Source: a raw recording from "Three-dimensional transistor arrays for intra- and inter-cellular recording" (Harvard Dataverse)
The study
The authors build arrays of three-dimensional field-effect transistors to record electrical signals within and between electrogenic cells, including cardiomyocytes.

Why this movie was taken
To check the cultures before electrical recording; it is not a transistor recording. It shows cultured HL-1 cells (mouse atrial cardiomyocyte line) loaded with Fluo-4 AM, at low magnification. No stimulus or drug is recorded; the medium is given as Tyrode's solution, temperature unknown. Two panels show the same field. Top: fluorescence at fixed contrast, gamma 0.7; brightening of a cell reports rising intracellular calcium; the brightest spots are clipped. Bottom: dF/F against a centred 4.1 s running mean; mid-grey is no change, white +29%, black -29%. It suppresses slow changes, and dark means below the running mean, not below rest. About 2.2 µm per pixel. 304 frames, 0.1 s apart, cover the whole 30.4 s source video; real time is inferred from its "1X" label. Each frame averages 3 video frames; the camera rate is unknown (perhaps 10-15 Hz). The source is a compressed, downscaled 8-bit video: dF/F is uncalibrated and blocky texture is an artefact. Black rectangles hide labels and the scale bar.

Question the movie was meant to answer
Does calcium change over time in these unstimulated cells, and if so, where and with what timing across the field?

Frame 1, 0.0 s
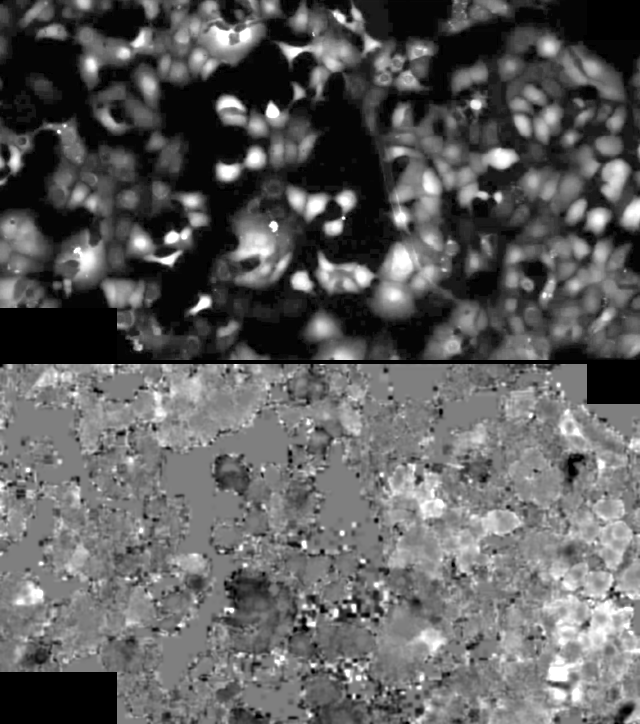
HL-1 cells are immortalised mouse atrial cardiomyocytes that keep much of the heart's excitation machinery. In such cells a spontaneous depolarisation opens L-type calcium channels, the entering calcium triggers ryanodine receptors to release more from the sarcoplasmic reticulum, and SERCA and the sodium-calcium exchanger then clear it. Gap junctions can pass the depolarisation to neighbours, so a well-coupled sheet fires almost together, while gaps or poor coupling leave separate groups. With no stimulus recorded, Fluo-4 tests whether these cells cycle calcium on their own and how widely they share timing.

The culture is uneven: cells pack closely on the right side, while cell-free gaps divide the left and centre into clusters. Resting brightness differs greatly between cells, which probably reflects dye loading, thickness and cell health as much as calcium, so the brightest rounded cells are not necessarily the active ones.

Calcium already appears raised in a group of neighbours at the lower right and in smaller patches nearer the centre, all above their local mean, while the large central-left cluster lies below its own. Several raised cells have brighter rims than centres, perhaps because cytosolic calcium changes more than nuclear calcium. One frame cannot separate rise from decay, or show whether these groups are coupled.

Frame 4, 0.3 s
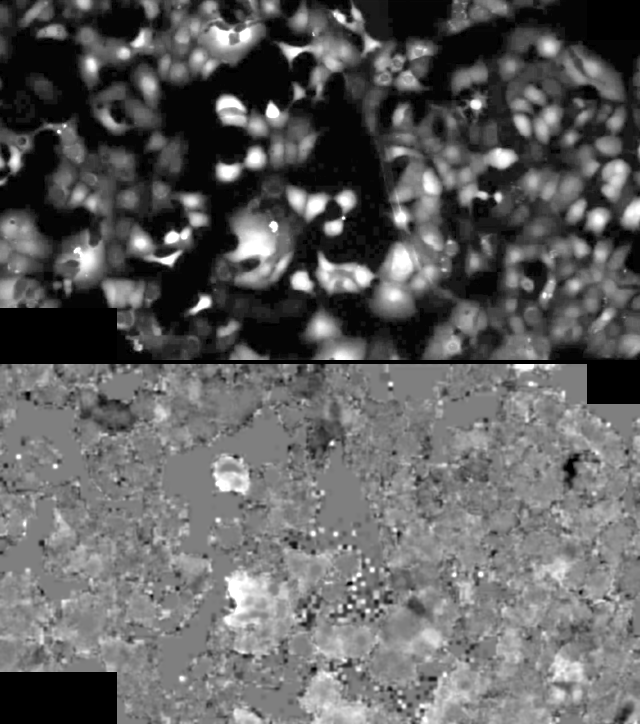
Calcium transients are appearing in different cell groups in sequence rather than across the whole culture at once. The lower-right cells are at their peak at 0.0 s and then fall, probably through clearance by SERCA and sodium-calcium exchange, whereas cells beside the gap and at the upper right still rise to a peak at 0.1 s. Cells at the bottom centre, the nearby elongated cluster and cells at the far left edge also rise by 0.1 s, the separate upper-centre-left pair by 0.2 s, and the large central-left cluster last, recovering from below its mean before brightening strongly at 0.3 s.

This activity spans several hundred micrometres in about 0.3 s, far faster than calcium diffusion. Within the right side it fits electrical spread through gap junctions, each action potential triggering local release. It is not a simple right-to-left wave, because the left edge, farthest away, fires with the right side and before the clusters in between. Independent pacemakers that happen to fire close together remain possible until the sequence repeats. The upper sheet, upper-left and upper-centre cells keep falling and do not take part.

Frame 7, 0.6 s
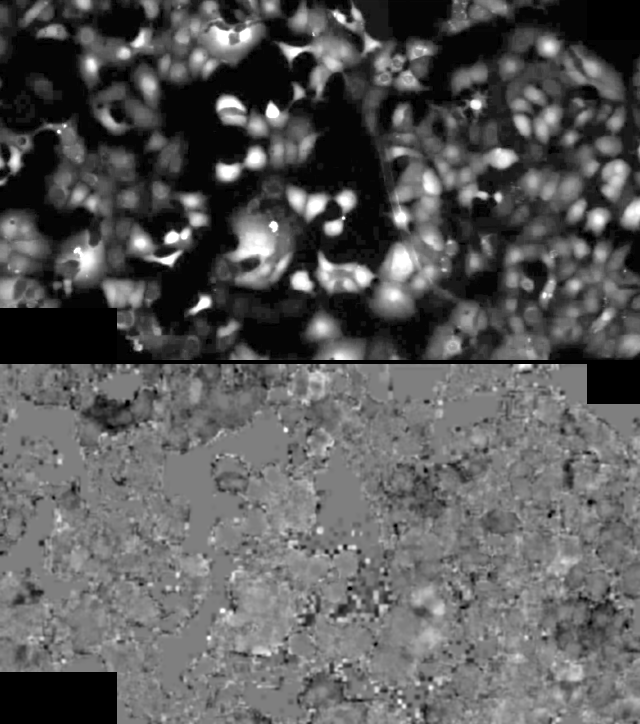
Calcium is now being cleared in the groups that fired first, while activity returns to upper cells that were between beats. The large central-left cluster peaks at 0.3-0.4 s and then decays gradually, with about half to two-thirds of its Fluo-4 rise still present at 0.6 s. The separate pair and the bottom-centre cells approach or drop below their means, as does part of the lower-right population. Removal over several tenths of a second suggests SERCA refilling the sarcoplasmic reticulum with help from sodium-calcium exchange, although dye binding and slow nuclear exchange can prolong the signal.

Small cells between the pair and the central gap rise modestly from 0.4 s. Upper-centre cells beside the gap, below their mean at 0.3 s, brighten at 0.5 s, and others farther up follow at 0.6 s. The upper-left cells and the sheet beside them have been falling since 0.0 s, so they are probably finishing an earlier beat rather than being silent: this region is out of phase, not inactive. Its activity could be a delayed electrical spread through weakly coupled cells or a separate pacemaker. Two spots right of the central gap stay raised, so timing still differs locally.

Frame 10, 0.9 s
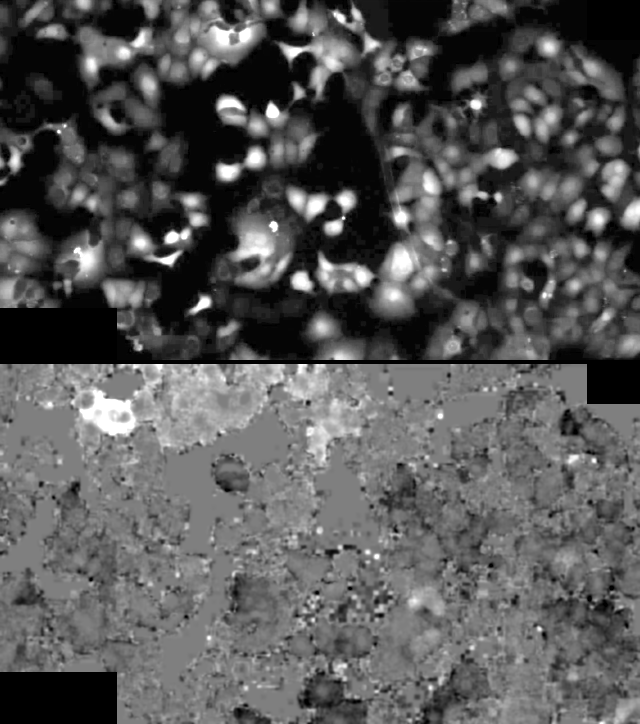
The calcium activity has now reached the upper-left cells, the last large group still below its mean, while the groups that fired first keep recovering. The upper-centre cells beside the gap brighten strongly at 0.7 s. By 0.8 s the whole upper sheet to their left is up, along with the upper-left cells at its far end. Within the 0.1 s sampling, this stretch of several hundred micrometres rises almost together, as expected if gap junctions carry an action potential through it. The pause before it rose suggests a slow, weakly coupled entry, though a local pacemaker could also fire the sheet.

The upper-left cells are brighter still at 0.9 s, while the upper-centre cells are already fading. Round centres, probably nuclei, change less than the surrounding cytoplasm, supporting the earlier idea that cytosolic calcium dominates the signal. The central-left cluster drops below its mean, as do more right-hand cells, consistent with continued clearance.

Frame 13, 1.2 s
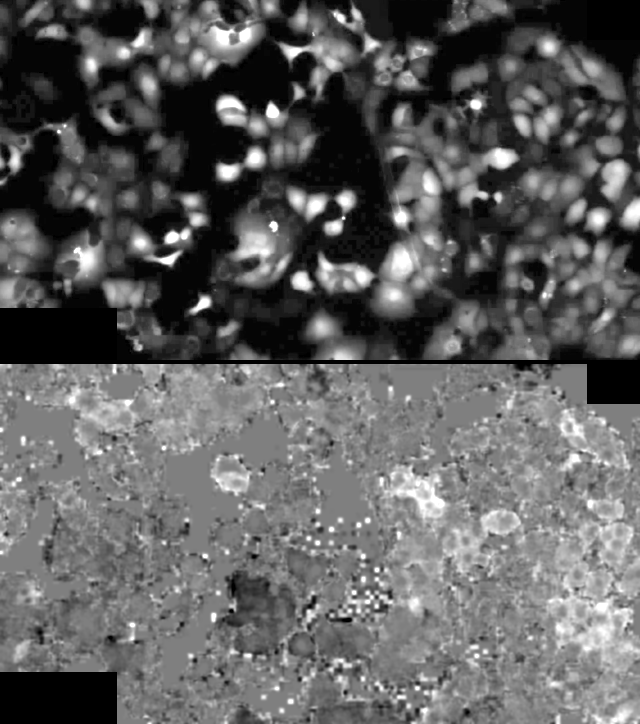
The right-hand population is starting a second calcium cycle, so these unstimulated cells are firing repeatedly. Small cells at the lower right rise first, faintly at 1.0 s and strongly at 1.1 s. By then cells several hundred micrometres away, at the right edge and beside the central gap, are up too, and the upper-right cells follow at 1.2 s. This spread again suggests gap-junctional conduction from a pacemaker in or near the lower right, although sampling this coarse cannot locate it.

The separate pair rises again at 1.1-1.2 s, about 1 s after its first rise. The central-left cluster, also late last time, is still below its mean, and the bottom-centre cells are only recovering toward theirs. This partial repeat makes independent pacemakers less likely, but the order is not yet complete. The upper-left cells meanwhile fade sharply by 1.1 s, probably through SERCA and sodium-calcium exchange, ending their delayed first transient just as the right side fires again.

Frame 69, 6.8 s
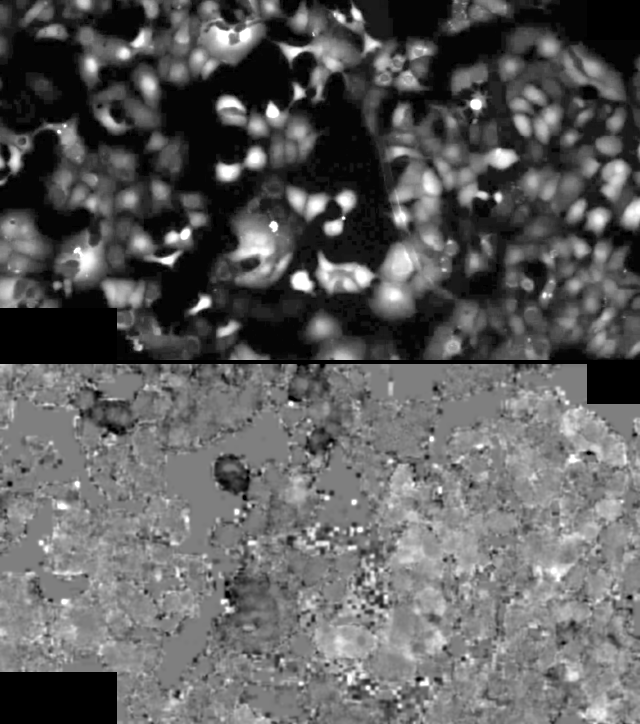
These cells are still firing about 5 s later, but their groups have drifted against each other. The right-hand population beats every 1.2-1.4 s, starting at 2.4, 3.8, 5.1 and 6.3 s, while the separate pair beats every 1.1-1.25 s, at 2.2, 3.4, 4.7 and 5.8 s. The pair's lead grows from about 0.2 to 0.5 s, although both rose nearly together at 1.1-1.2 s. Such steady drift fits separate pacemakers better than a variable conduction delay, so the earlier argument against independent pacemakers was too strong.

The left is not one unit either. The upper-centre cells and upper sheet fired about 0.5 s after the pair in the first cycle, but the upper centre rises before it at 2.0 s and falls into step from 3.4 s. In the last cycle the pair leads, the central-left cluster and upper-centre cells start by 6.0 s, and the upper sheet and upper-left cells are up by 6.2 s. The upper region may therefore have its own focus, now captured by the pair's rhythm. The left-edge cells rise only at 6.4 s, with the right-hand cells.

Bottom-centre cells fire strongly until 4.0 s and then only weakly, so excitation probably enters them less well. One patch beside the pair rises slowly from about 4.8 s, peaks near 6.2 s and remains high at 6.6 s, probably slow, poorly coupled release.

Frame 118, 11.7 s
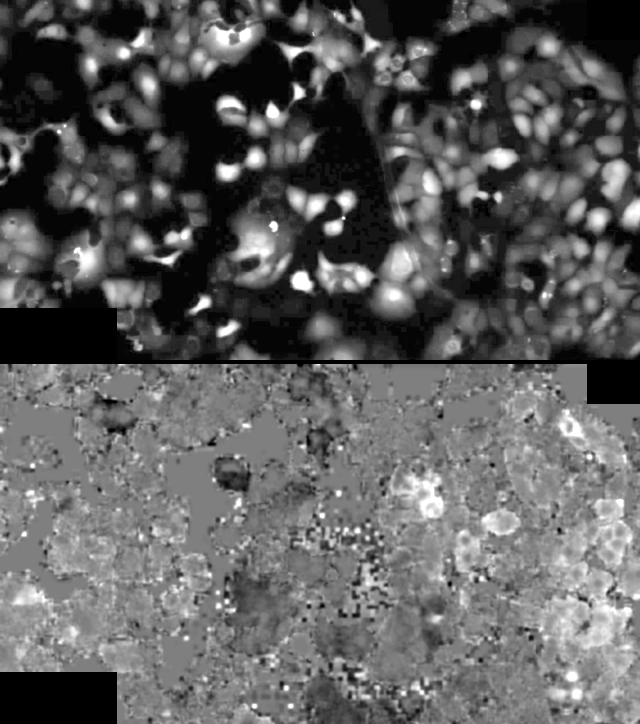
The cells are still cycling calcium, and the faster left rhythm has slipped past the right-hand one. From 6.8 s the separate pair fires at 7.1, 8.4, 9.5 and 10.6 s, but the right-hand population only at 7.7, 9.2 and 10.2 s. The pair's lead grows to about 0.8 s by 8.4 s, and so at 10.5 s right-hand cells beside the gap are already up when the pair fires. This is continued drift, not a sudden reversal, and fits separate pacemakers with at most weak coupling. In the last left beat, central-left cells start at 10.8 s, upper-centre cells are up by 11.0 s, and the upper sheet and upper-left cells by 11.1 s, so these groups now share a rhythm.

The right side relaxes below its mean and fires again, with the lower right leading at 11.6 s and the right edge and gap-side cells following at 11.7 s. This strengthens the case for a pacemaker near there. Left-edge cells also rise at 11.5-11.6 s, almost 1 s after the pair; they have fired at a nearly constant 1.3 s interval, so they may form a third group.

A small lower-right patch roughly doubles its signal and stays high from 10.4 to 11.2 s, probably because of slower clearance or repeated local release.

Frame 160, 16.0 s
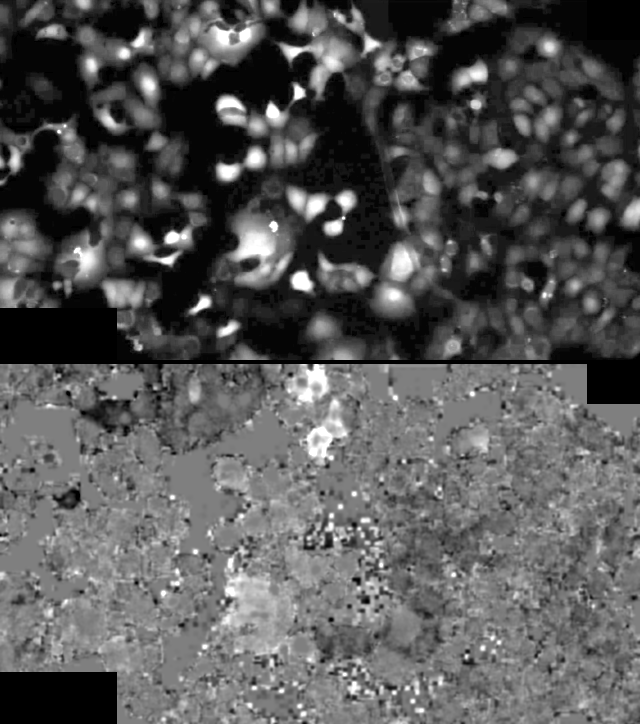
The right-hand population has paused while the left side keeps beating. It fires once more, from the lower right at 13.0 s across to the gap by about 13.1 s, and then shows no shared calcium rise through 16.0 s, although it had fired about every 1.3 s. Its Fluo-4 fluorescence then sinks steadily, by half in 1.1-1.6 s and by about nine tenths in roughly 3 s, so most cells are near rest by 16.0 s. Because that decline is as slow as the former beat interval, these cells had probably been beating on calcium that never fully cleared; slow nuclear exchange and dye binding may contribute. The elongated cluster sinks with them. The lower-right pacemaker may have stopped, or its impulses may be failing to spread.

The left side fires regardless, so it does not depend on the right. Left-edge cells start at 15.3-15.4 s, more of the lower left and the separate pair are up by 15.7 s, the central-left cluster by 15.9 s, and the upper-centre cells between 15.9 and 16.0 s, while the upper sheet and upper-left cells are still recovering. The left edge keeps its steady 1.3 s interval. It fired about 0.5 s before the pair at 11.5 and 12.8 s but only 0.2 s before it at 14.1 and 15.4 s, so it is probably a separate focus that now leads or has locked to the pair.

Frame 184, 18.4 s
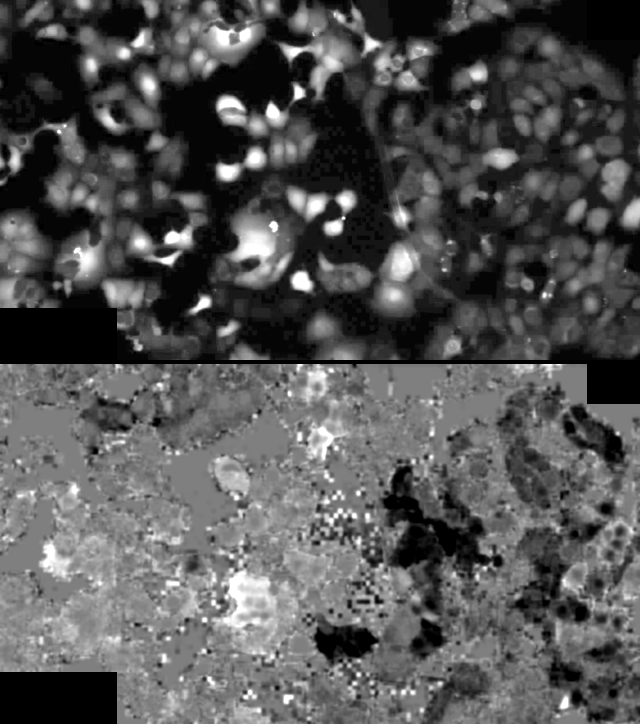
The right-hand population is starting to fire again after its pause. At 18.4 s calcium rises in a ring of cytoplasm around still-dark, probably nuclear, centres in cells along the right edge and lower right; these were quiet at 18.3 s. Release therefore probably begins in the cytosol, with the nucleus following by diffusion, as in rat ventricular myocytes, where the nuclear transient lags the cytoplasmic one (PMC6373492). The lower right is again among the first to rise, while gap-side cells and the elongated cluster have not joined. A resumed pacemaker or restored conduction could explain this. The deepening dark signal beforehand does not mean falling calcium: raw fluorescence is almost flat from about 17 s, so these cells had reached rest, and the centred mean already includes later, brighter frames.

The left side keeps a rhythm of about 1.1-1.3 s. After the upper sheet and upper-left cells fire at 17.4-17.5 s, the left edge leads again at 17.9 s and the separate pair at 18.0-18.1 s, then the central-left cluster at 18.3 s and the upper-centre cells at 18.3-18.4 s. Its unchanged order and timing through the right-hand silence support pacing independent of the right.

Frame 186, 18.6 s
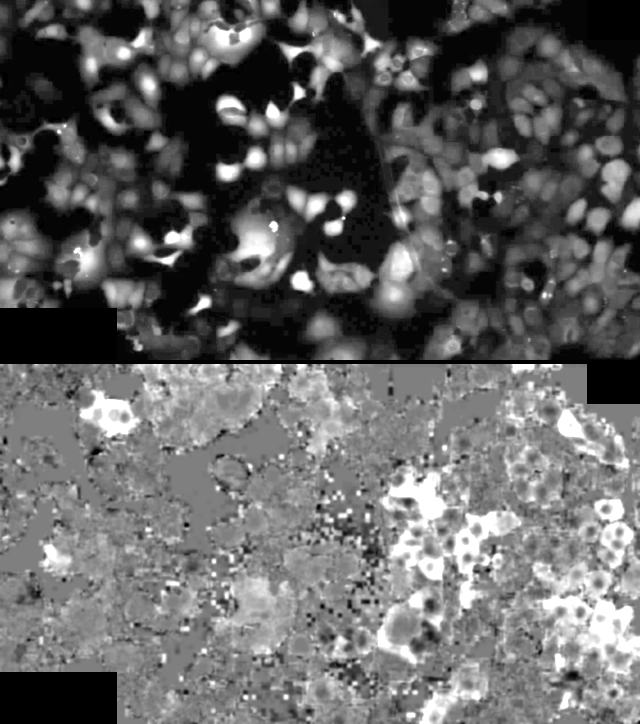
The whole right-hand population has been recruited into the first beat after its pause. Calcium rises strongly along the right edge and lower right by 18.5 s, with the upper-right strip and the first gap-side cells starting. The remaining gap-side cells, the elongated cluster and the bottom-centre cells follow at 18.6 s. This front moves at roughly 4 mm/s, too fast for calcium diffusion and at the slow end of gap-junctional conduction reported for HL-1 lines, 4-41 mm/s (PMC3938655). Because the first visible beat crosses the domain, its pathways were probably ready to conduct, so the pause more likely arose at the pacemaker or its exit than from widespread uncoupling.

Many gap-side cells now brighten around darker, probably nuclear, centres, supporting cytosolic release first. In raw fluorescence the rise is about 1.5 times that of the last beat before the pause, yet its peak stays lower, because it starts from rest instead of from uncleared calcium. Fuller stores after the rest may add to the rise, but dye signals alone cannot show store content.

The left side finishes its own beat: the upper sheet and upper-left cells fire at 18.5-18.6 s, about 1.1 s after their last transient, while the pair and central-left cluster recover.

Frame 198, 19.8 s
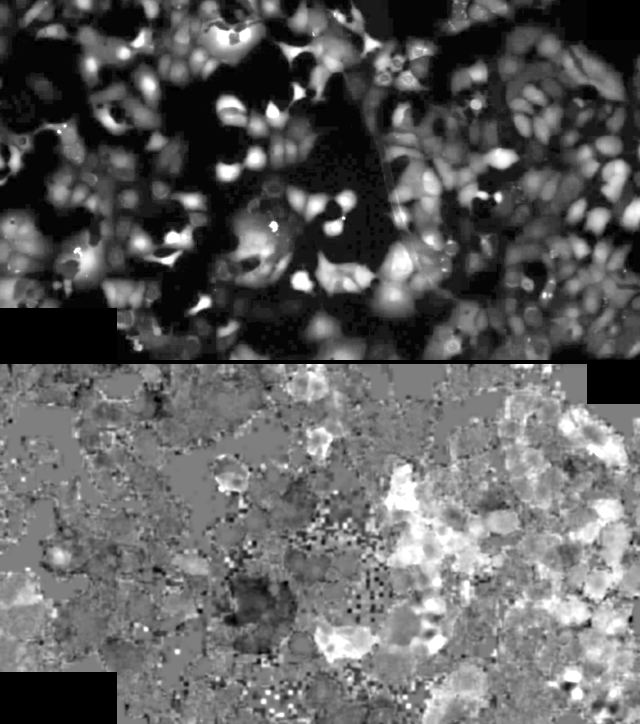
The right-hand population has resumed repeated firing, while the left side loses its regular timing. The post-pause transient barely clears before the next beat: by 19.4 s raw fluorescence has lost only about a fifth of its rise, although it fades against the local mean. Calcium then rises again from 19.5 s along the right edge, lower right and some gap-side cells, and the elongated and bottom-centre clusters join by 19.8 s, about 1.1 s after their last main rise in the elongated cluster. The second rise adds to the first, carrying most cells back to their level before the pause, so calcium builds up over two beats as a recovered pacemaker fires faster than the cells clear.

Nuclear centres probably contribute: many peak about 0.5 s after the surrounding cytoplasm, and they stand out less in this second beat, consistent with calcium entering and leaving slowly. In one large gap-side cell, the ring seen at 18.8 s fills its centre by 19.4 s; that cell and a lower-right patch stay high between beats, suggesting slow release or clearance.

The left edge climbs slowly from 19.2 s, and the separate pair, expected near 19.3 s, rises only at 19.8 s. Upper-centre cells rise from 19.7 s while the central-left cluster is still low, reversing their usual order. Right-side activity may have entered through the upper centre, 0.1-0.2 s after the gap-side cells, although a second left-side focus is possible.

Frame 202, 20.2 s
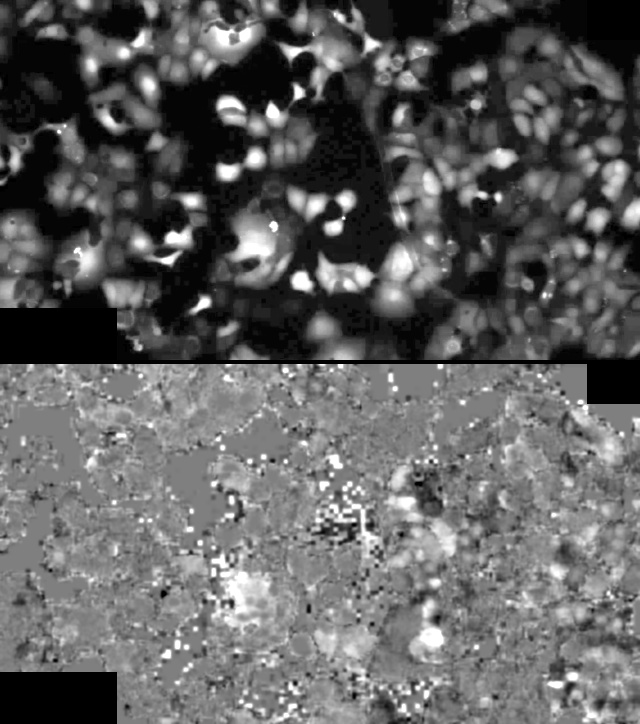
The left side completes its late beat in an altered order, while the right-hand population slowly clears calcium. The upper-centre cells reach half their rise at about 19.7 s, the sheet next to them at 19.8 s, and the rest of the sheet and the upper-left cells between 19.8 and 19.9 s, almost together. The central-left cluster, normally early, stays low until 20.0 s, starts recovering at 20.1 s and brightens strongly only at 20.2 s, also in raw fluorescence. Its interval is roughly 1.9 s, against about 1.35 s for the upper sheet.

The cluster can therefore still fire. Its lateness probably reflects excitation arriving by a slower route, or a conduction delay at its border. Because the upper centre leads the sheet as it normally does, one front starting or entering there explains the upper region well; sampling this coarse cannot say whether that front came from the right side or from a shifted left-side focus.

Right-hand transients fade only in part by 20.2 s, most in the lower right and hardly at all in the elongated cluster, and a few gap-side patches remain high, consistent with slow and uneven clearance.

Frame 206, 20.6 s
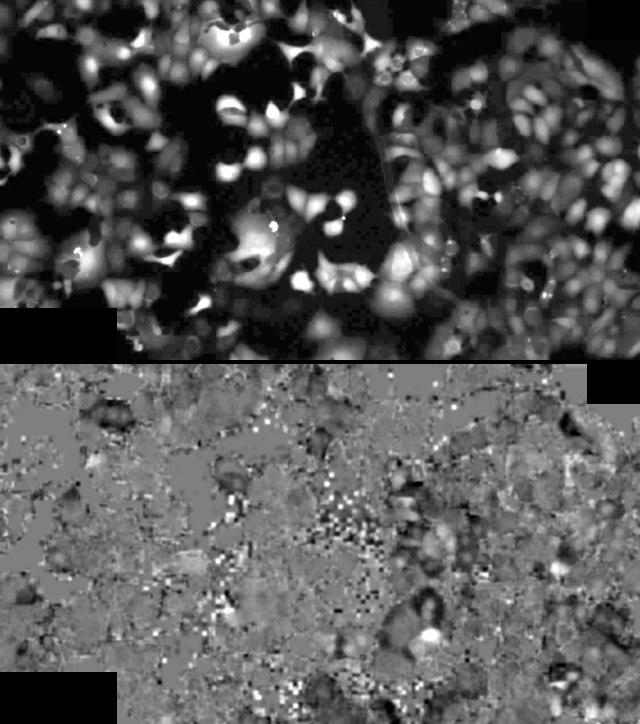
The culture is between beats: the left side finishes its late beat and the right-hand population relaxes, though still far above its level during the pause, with no new group firing. The central-left cluster keeps most of its Fluo-4 rise at 20.3 s, loses about half by 20.5 s and is near its mean at 20.6 s. This fall is about as fast as after its first transient, so clearance seems intact, and its delay more likely arose in excitation than in calcium handling. Its late firing recruits no visible neighbours, probably because those that had just fired were still refractory. The upper-left cells and some upper-centre cells drop below their means from 20.4 s.

Beside the central gap, one right-hand cell keeps a raised centre while the surrounding cytoplasm darkens, the reverse of the bright rings at 18.4-18.6 s. This supports calcium leaving the nucleus slowly after SERCA and sodium-calcium exchange clear the cytosol. A neighbouring spot stays high throughout, so its calcium clears more slowly or is still being released.

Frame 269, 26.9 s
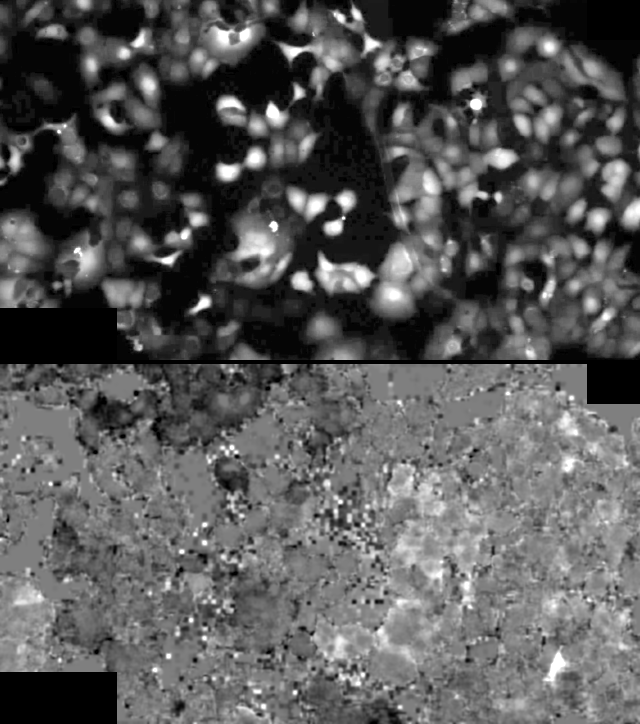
The left side has regained its usual firing order, but calcium activity now stops short of the upper sheet. The separate pair is up at 25.7 s, the central-left cluster starts at 25.9 s, and the upper-centre cells fire by 26.0-26.1 s. The upper sheet and upper-left cells, which last fired at 24.8 s and usually follow within about 0.2 s, show no transient through 26.9 s. Excitation probably fails at the weakly coupled border beside the upper centre, although a separate pacemaker for the sheet may have skipped a beat.

The right-hand population has meanwhile beaten at intervals of 1.0-1.3 s, on average faster than before its pause. In its latest beat the lower right leads at 26.4 s, the right edge and first gap-side cells follow at 26.5-26.6 s, and the elongated cluster joins by 26.9 s. Calcium again rises around darker, probably nuclear, centres. The upper-centre cells followed the gap side by only 0.2 s near 21 and 22.2 s, and rose before or with the pair, as if the right still drove them. That delay then grew to about 0.7 s by 25.9 s while the pair regained its lead, which fits two drifting rhythms better than fixed conduction, so right-side entry is at most intermittent. The left-edge cells climb slowly into another beat from about 26.3 s.

